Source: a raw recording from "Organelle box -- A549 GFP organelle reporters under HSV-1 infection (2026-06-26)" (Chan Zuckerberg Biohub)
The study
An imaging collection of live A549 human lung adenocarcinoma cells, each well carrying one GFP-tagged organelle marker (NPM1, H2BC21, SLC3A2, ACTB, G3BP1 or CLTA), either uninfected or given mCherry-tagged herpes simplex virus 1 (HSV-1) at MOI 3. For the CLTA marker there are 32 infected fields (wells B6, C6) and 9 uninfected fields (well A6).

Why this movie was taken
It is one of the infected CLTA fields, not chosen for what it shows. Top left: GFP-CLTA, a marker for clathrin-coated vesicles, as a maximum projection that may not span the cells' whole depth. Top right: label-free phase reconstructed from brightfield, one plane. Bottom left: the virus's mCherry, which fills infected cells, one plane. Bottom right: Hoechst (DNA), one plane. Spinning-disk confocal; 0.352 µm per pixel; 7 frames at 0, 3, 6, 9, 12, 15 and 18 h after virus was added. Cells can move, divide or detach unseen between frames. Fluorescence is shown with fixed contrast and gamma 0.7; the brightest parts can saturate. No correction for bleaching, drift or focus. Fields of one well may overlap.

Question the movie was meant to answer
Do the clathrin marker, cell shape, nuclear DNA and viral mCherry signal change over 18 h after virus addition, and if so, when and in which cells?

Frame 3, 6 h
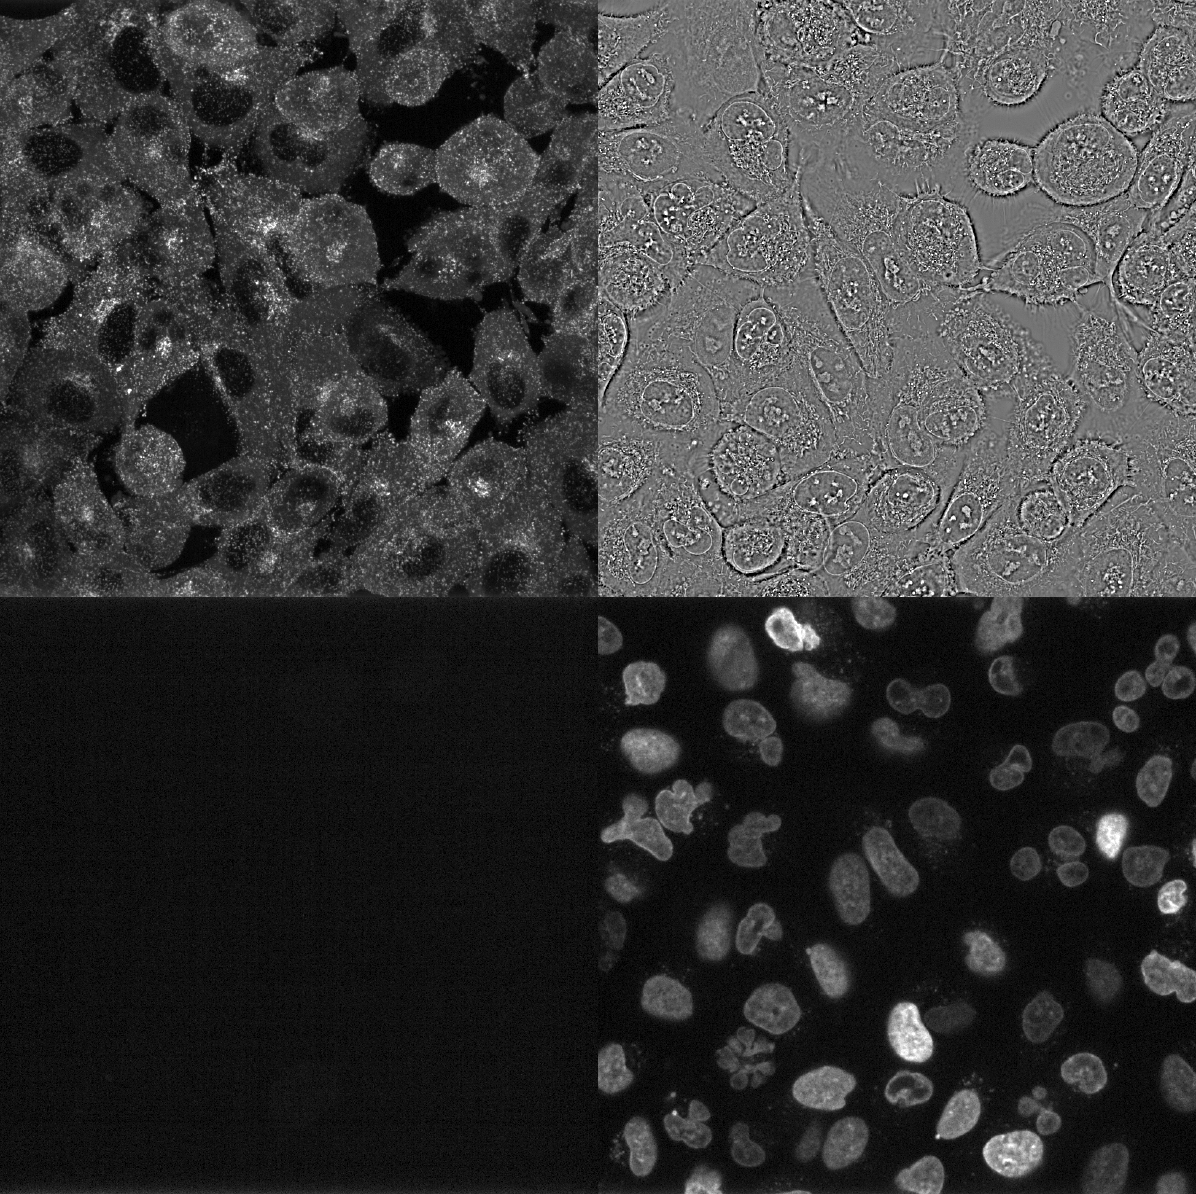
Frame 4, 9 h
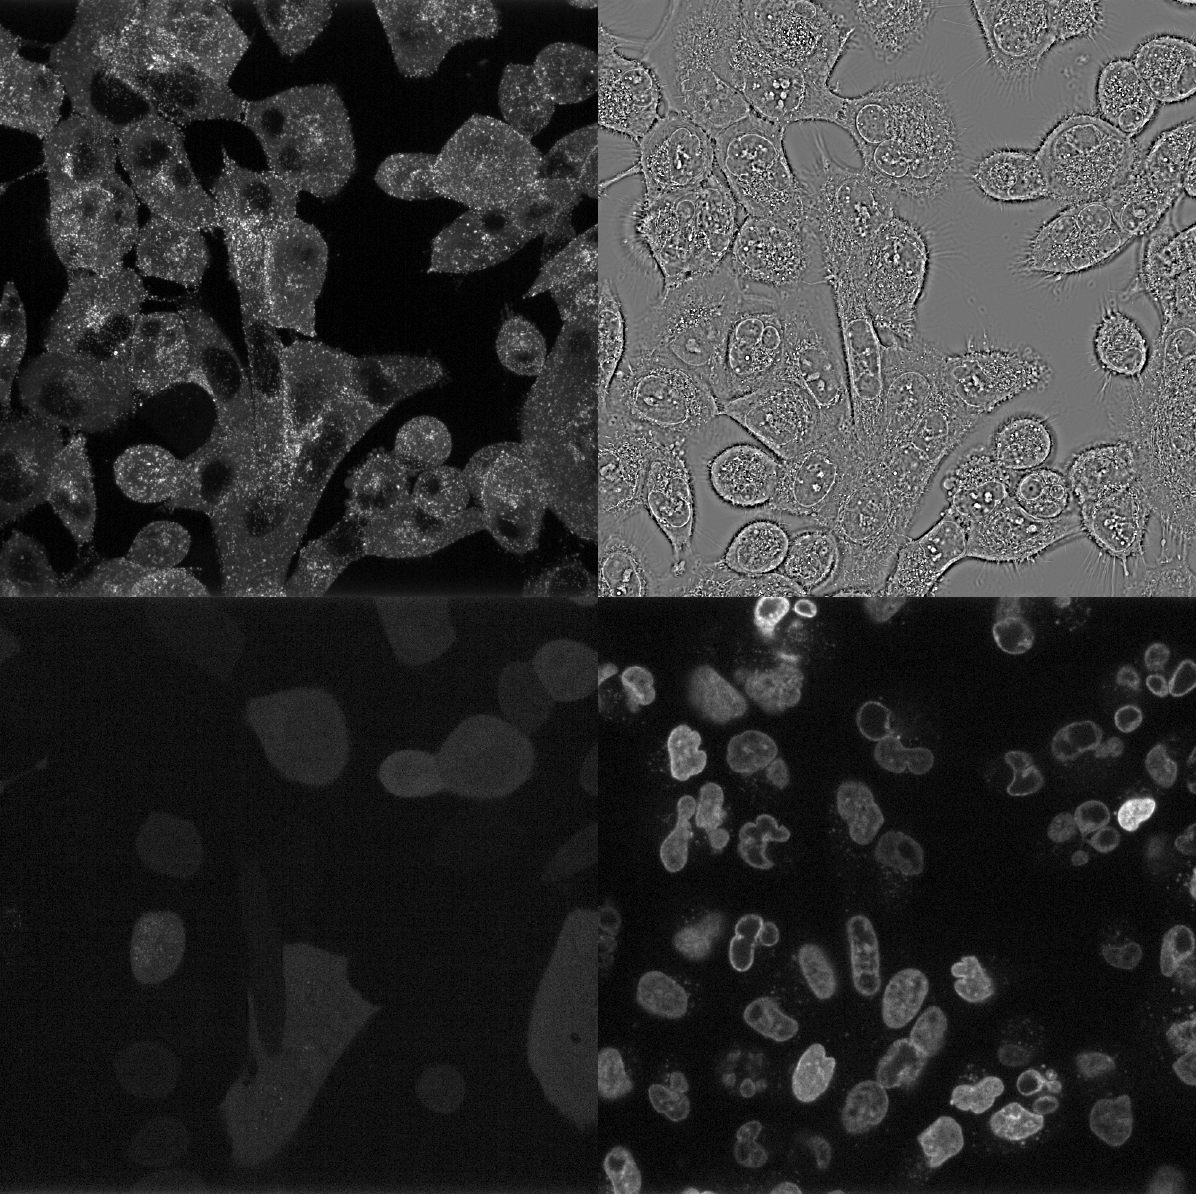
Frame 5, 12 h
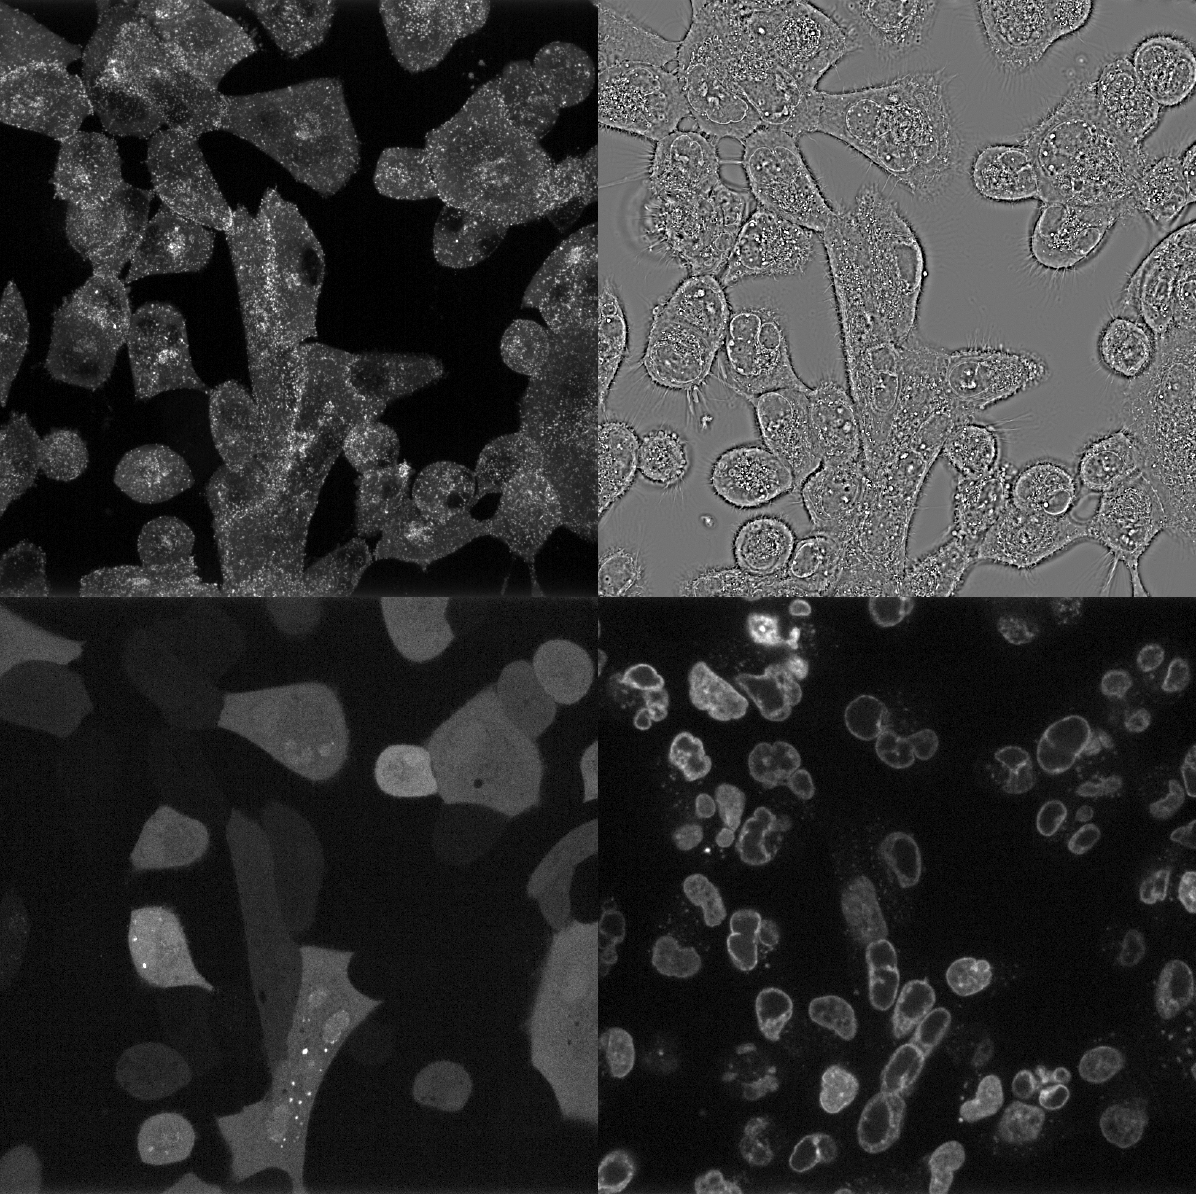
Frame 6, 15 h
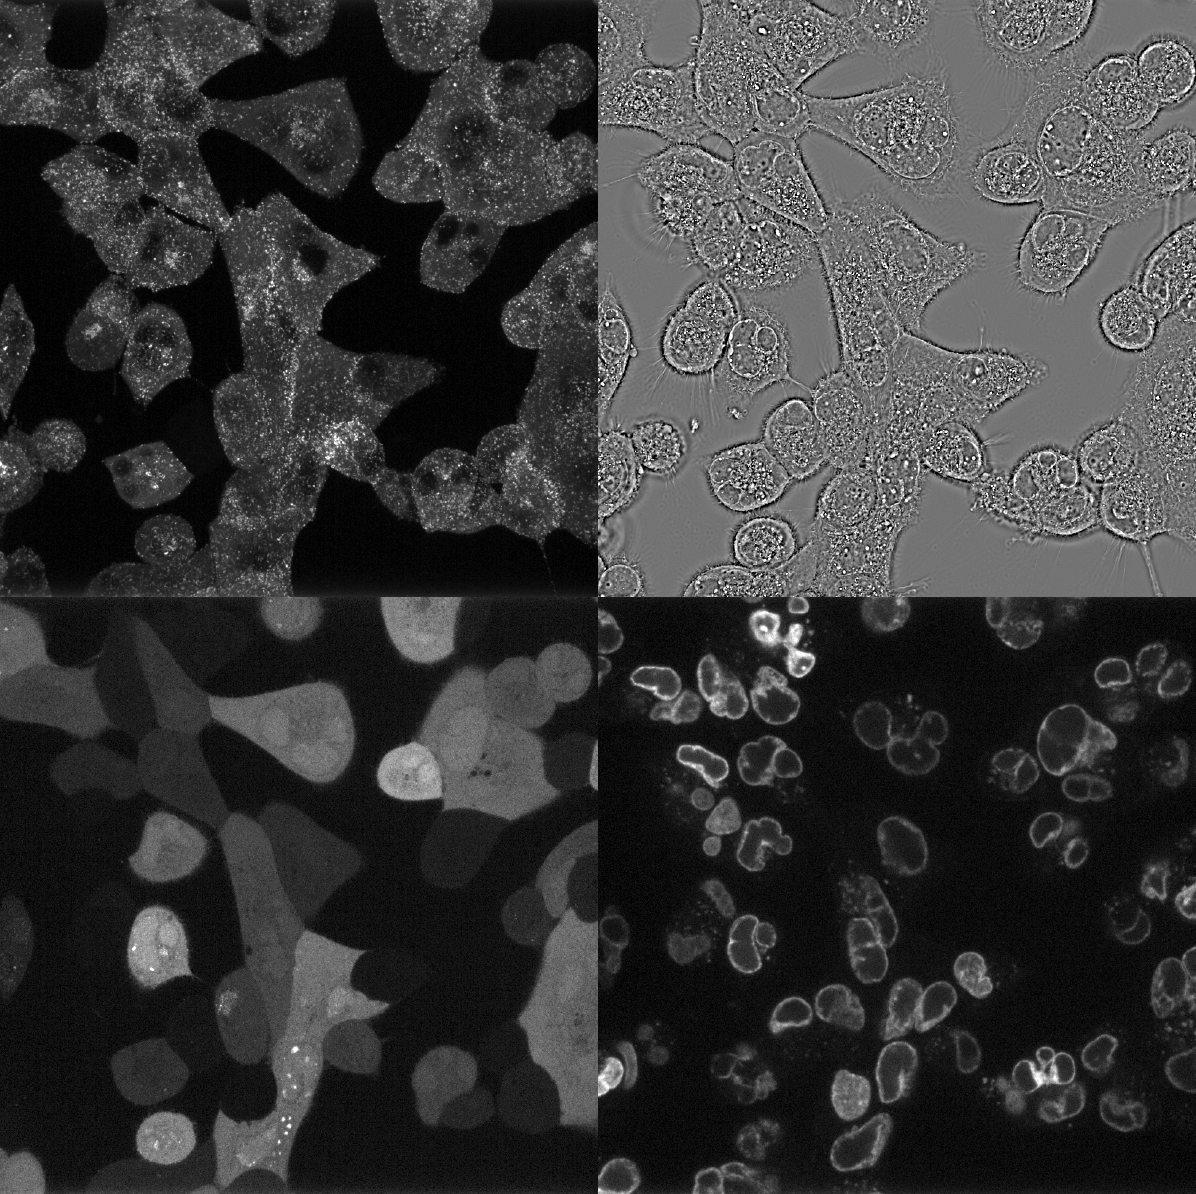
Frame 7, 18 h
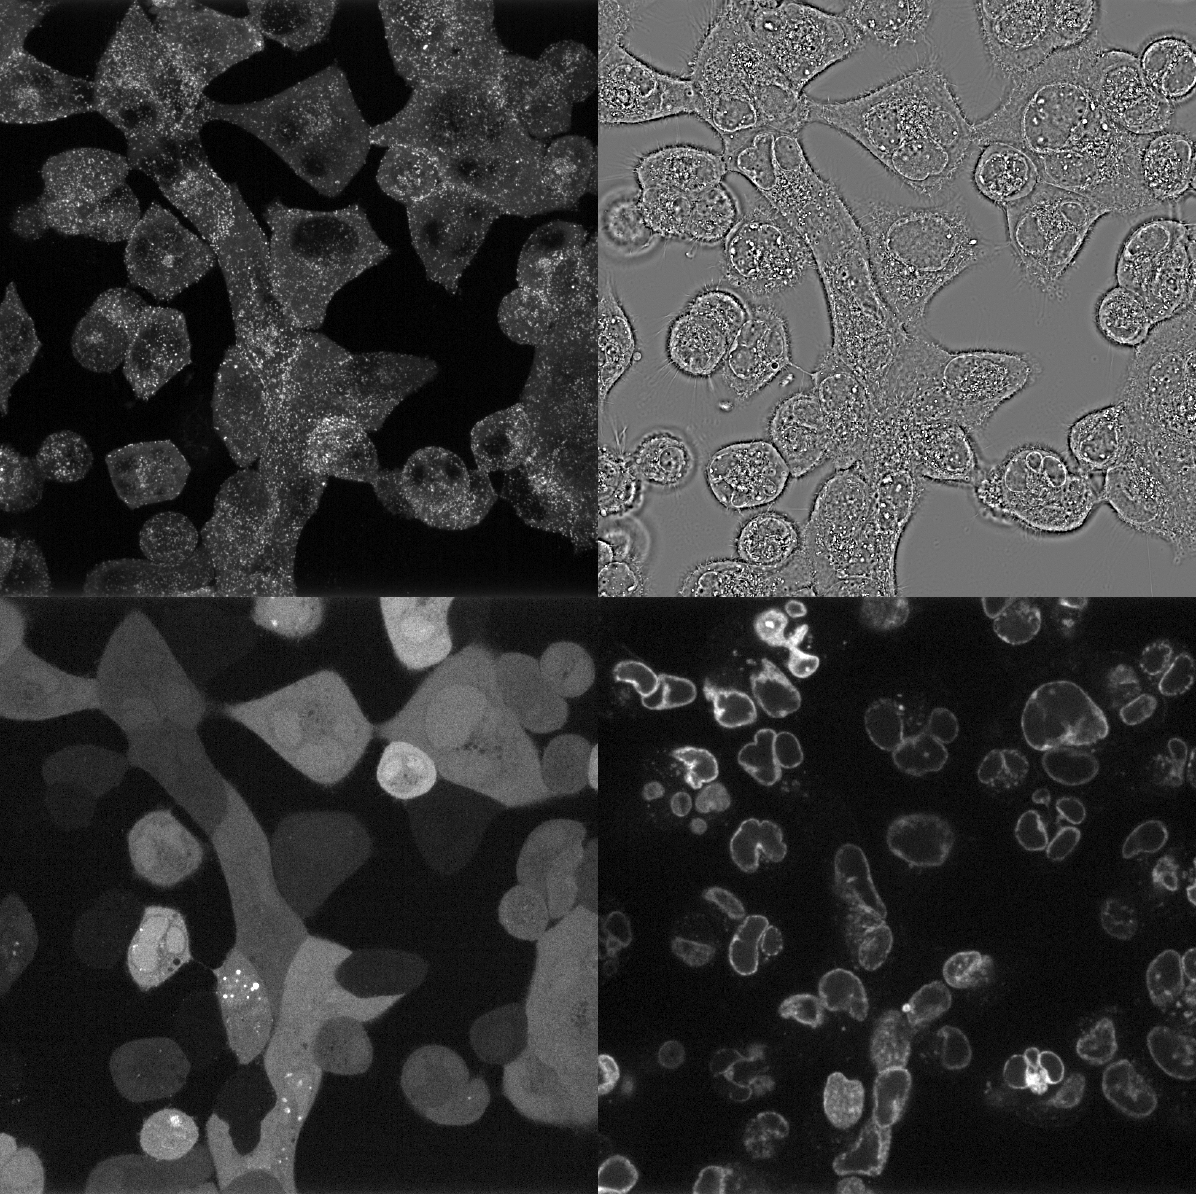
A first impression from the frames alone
Advanced nuclear remodelling with very low viral mCherry for about 9 h. Seen: this spread cell has rimmed Hoechst at 9 h with mCherry near background. By 18 h its nucleus is larger, yet the cell is still several times dimmer than the syncytium. Other cells at 6 h also marginate before measurable mCherry. Inference: genome replication and reporter accumulation may be uncoupled, through stalled late expression, host shutoff, a reporter-defective genome or a thin cell in the single imaged plane. Gating infection on mCherry would miss such cells.

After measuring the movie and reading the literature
Nuclear rim and viral red briefly out of step
In herpes-infected lung cells, 19 of 34 nuclei whose DNA had moved towards the rim at 6 hours showed no measurable viral red signal, but by 18 hours only 1 of 92 did not, and other cells turned red before their DNA moved, so the highlighted cell looks late and modestly dim rather than reporter-silent.

Tests that could not be run come first: no viral protein or genome stain, no 3D mCherry and no stated promoter exist here, so stalled expression, host shutoff and defective genomes are untested.

When HSV-1 replicates, its compartments push host DNA to the nuclear rim. The first reader saw a spread cell doing this with little viral mCherry and inferred that replication and reporter can be uncoupled. I measured Hoechst rim/core ratio and net mCherry in isolated nuclei of four infected and two uninfected movies. None of 424 control measurements passes the rim cut-off.

The named cell is real but overstated. At 9 h it is moderately rimmed with mCherry at the detection limit (3.3); by 12 h mCherry is 31, mid-range, then 59 and 68. Near-background signal is therefore seen in one clearly rimmed frame, not for nine hours. It stays 4.1-4.6-fold below the syncytium from 12 h, but about 30% of nuclei at 18 h are as dim or dimmer. Its nucleus ends only 1.13 times its starting area.

More broadly, 19 of 34 marginated nuclei lack measurable mCherry at 6 h, 20 of 68 at 9 h, 10 of 81 at 12 h, 1 of 87 at 15 h and 1 of 92 at 18 h. A stricter cut-off leaves 3 of 8 at 6 h and 2 of 30 at 9 h. Of 17 unique tracks that began this way, 13 were positive one frame later and 13 of 14 two frames later.

Several results count against a simple 'nucleus first' rule. mCherry-positive nuclei below the rim cut-off number 13 at 6 h and 54 at 9 h, including three unrimmed nuclei in the syncytium area; some others are lobed or defocused nuclei the index misses. Unmarginated negatives also turn red (13 of 47 from 6 h, 11 of 19 from 9 h), so the excess among marginated ones is weak at 6 h (p=0.03, uncorrected) and absent statistically at 9 h (p=0.47). One mildly rimmed nucleus stayed negative from 9 to 15 h.

Could the data form produce this? Projection cannot: Hoechst and mCherry are single slices. A single slice, 3-hour sampling, a detection floor and glow from neighbours can create or hide mismatches. Focus-related dimness is not excluded.

I infer asynchronous infection read by two loosely coupled signals. Published work already shows Hoechst margination with HSV-1 compartments (PMC6832731) and variable hours-long gaps between early and late reporters (PMC10901367). What remains is practical: in these four fields, gating on mCherry at 6-9 h misses some remodelled nuclei, and by 15 h almost none.

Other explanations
1. Stalled late expression, host shutoff or reporter-defective genome in the named cell (about 4%). For: about 4x dimmer than the syncytium; slows 15-18 h (59 to 68). Against: tenfold rise 9-12 h, not an outlier; the syncytium slows too (261 to 319). Needs viral-protein stain, genome FISH or sequencing: cannot be run.

2. Thin cell or partial volume as main cause of the late dimness (about 10%). For: single mCherry slice. Against: nucleus in focus; nuclear mCherry (68) close to cytoplasmic (73). Not excluded; 3D mCherry not available.

3. The syncytium is a biased reference: it is among the brightest structures and shares mCherry among several nuclei, possibly several genomes. Shown: three nuclei there carry net 46-48 at 9 h without rims. Inferred: shared cytoplasm or dose explains it.

4. Non-specific margination (dye loss, defocus, stress): unlikely. 0 of 424 control measurements pass, although control median rc drifts from about 0.3 to 0.55, so cells just above 1.11 are weakest.

5. Segmentation of clumps and fragments: contributes. Well-shaped outlines only: 14 of 25 (6 h), 16 of 56 (9 h), 1 of 67 (18 h) marginated nuclei negative.

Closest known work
Nearest, PMC6832731 (opened, passages): Hoechst plus EYFP-ICP4 HSV-1, live Vero cells, MOI 5; foci at 2 h, larger compartments about 4 h, chromatin moving to the edge as they expand; later in B cells (after 7.5 h). Same: Hoechst margination and its timing. Differs: immediate-early reporter; no count of marginated, reporter-negative cells in the passages read.
PMC10901367 (opened, passages): late mCherry-VP26 predicted 6.6 +/- 1.8 h after early YFP in single neurons, weakly correlated (R2 0.23); similar trends in Vero. Differs: no nuclear morphology in passages read.
PMC7948757 (opened, passages): ICP0/gC timestamp virus; wide variation of stages at each time at MOI 3. Differs: fibroblasts, no rim-versus-reporter count in passages read.
PMC12153267 (opened, passages): at 24 h, MOI 5, 25% of HeLa cells immediate-early positive, late-reporter negative. Differs: flow cytometry.
PMC6570482 (opened, passages): variable onset and rate of ICP4-YFP expression. Differs: immediate-early reporter, fibroblast time-lapse.
Abstract only: PMC5378911, PMC8673650, PMC11180103.
Left as new: only the counts for this A549 dataset and this mCherry virus.

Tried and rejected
- My first wording, that nuclear change precedes red signal by hours, was dropped: the opposite order is as visible.
- My first forward count summed tracks that recurred between start times; replaced by 17 unique tracks.
- Rank correlation of margination with mCherry: positive but weak, 0.20 to 0.61 from 6 h except 0.12 in C6_8 at 15 h; not proof of tight coupling.
- Other low-mCherry marginated nuclei (net 3-10 at 15-18 h): mostly late in margination or still rising; one B6_3 nucleus fell from 18.8 to 9.5 beside bright cells.
- The backward track of the B6_1 18 h nucleus jumped to its left neighbour (a check versus image 33); that neighbour is used only as its own case.
- Field overlap by phase correlation: inconclusive, no positive control.
- Thickness correction: impossible, single mCherry plane. mCherry saturation: negligible.

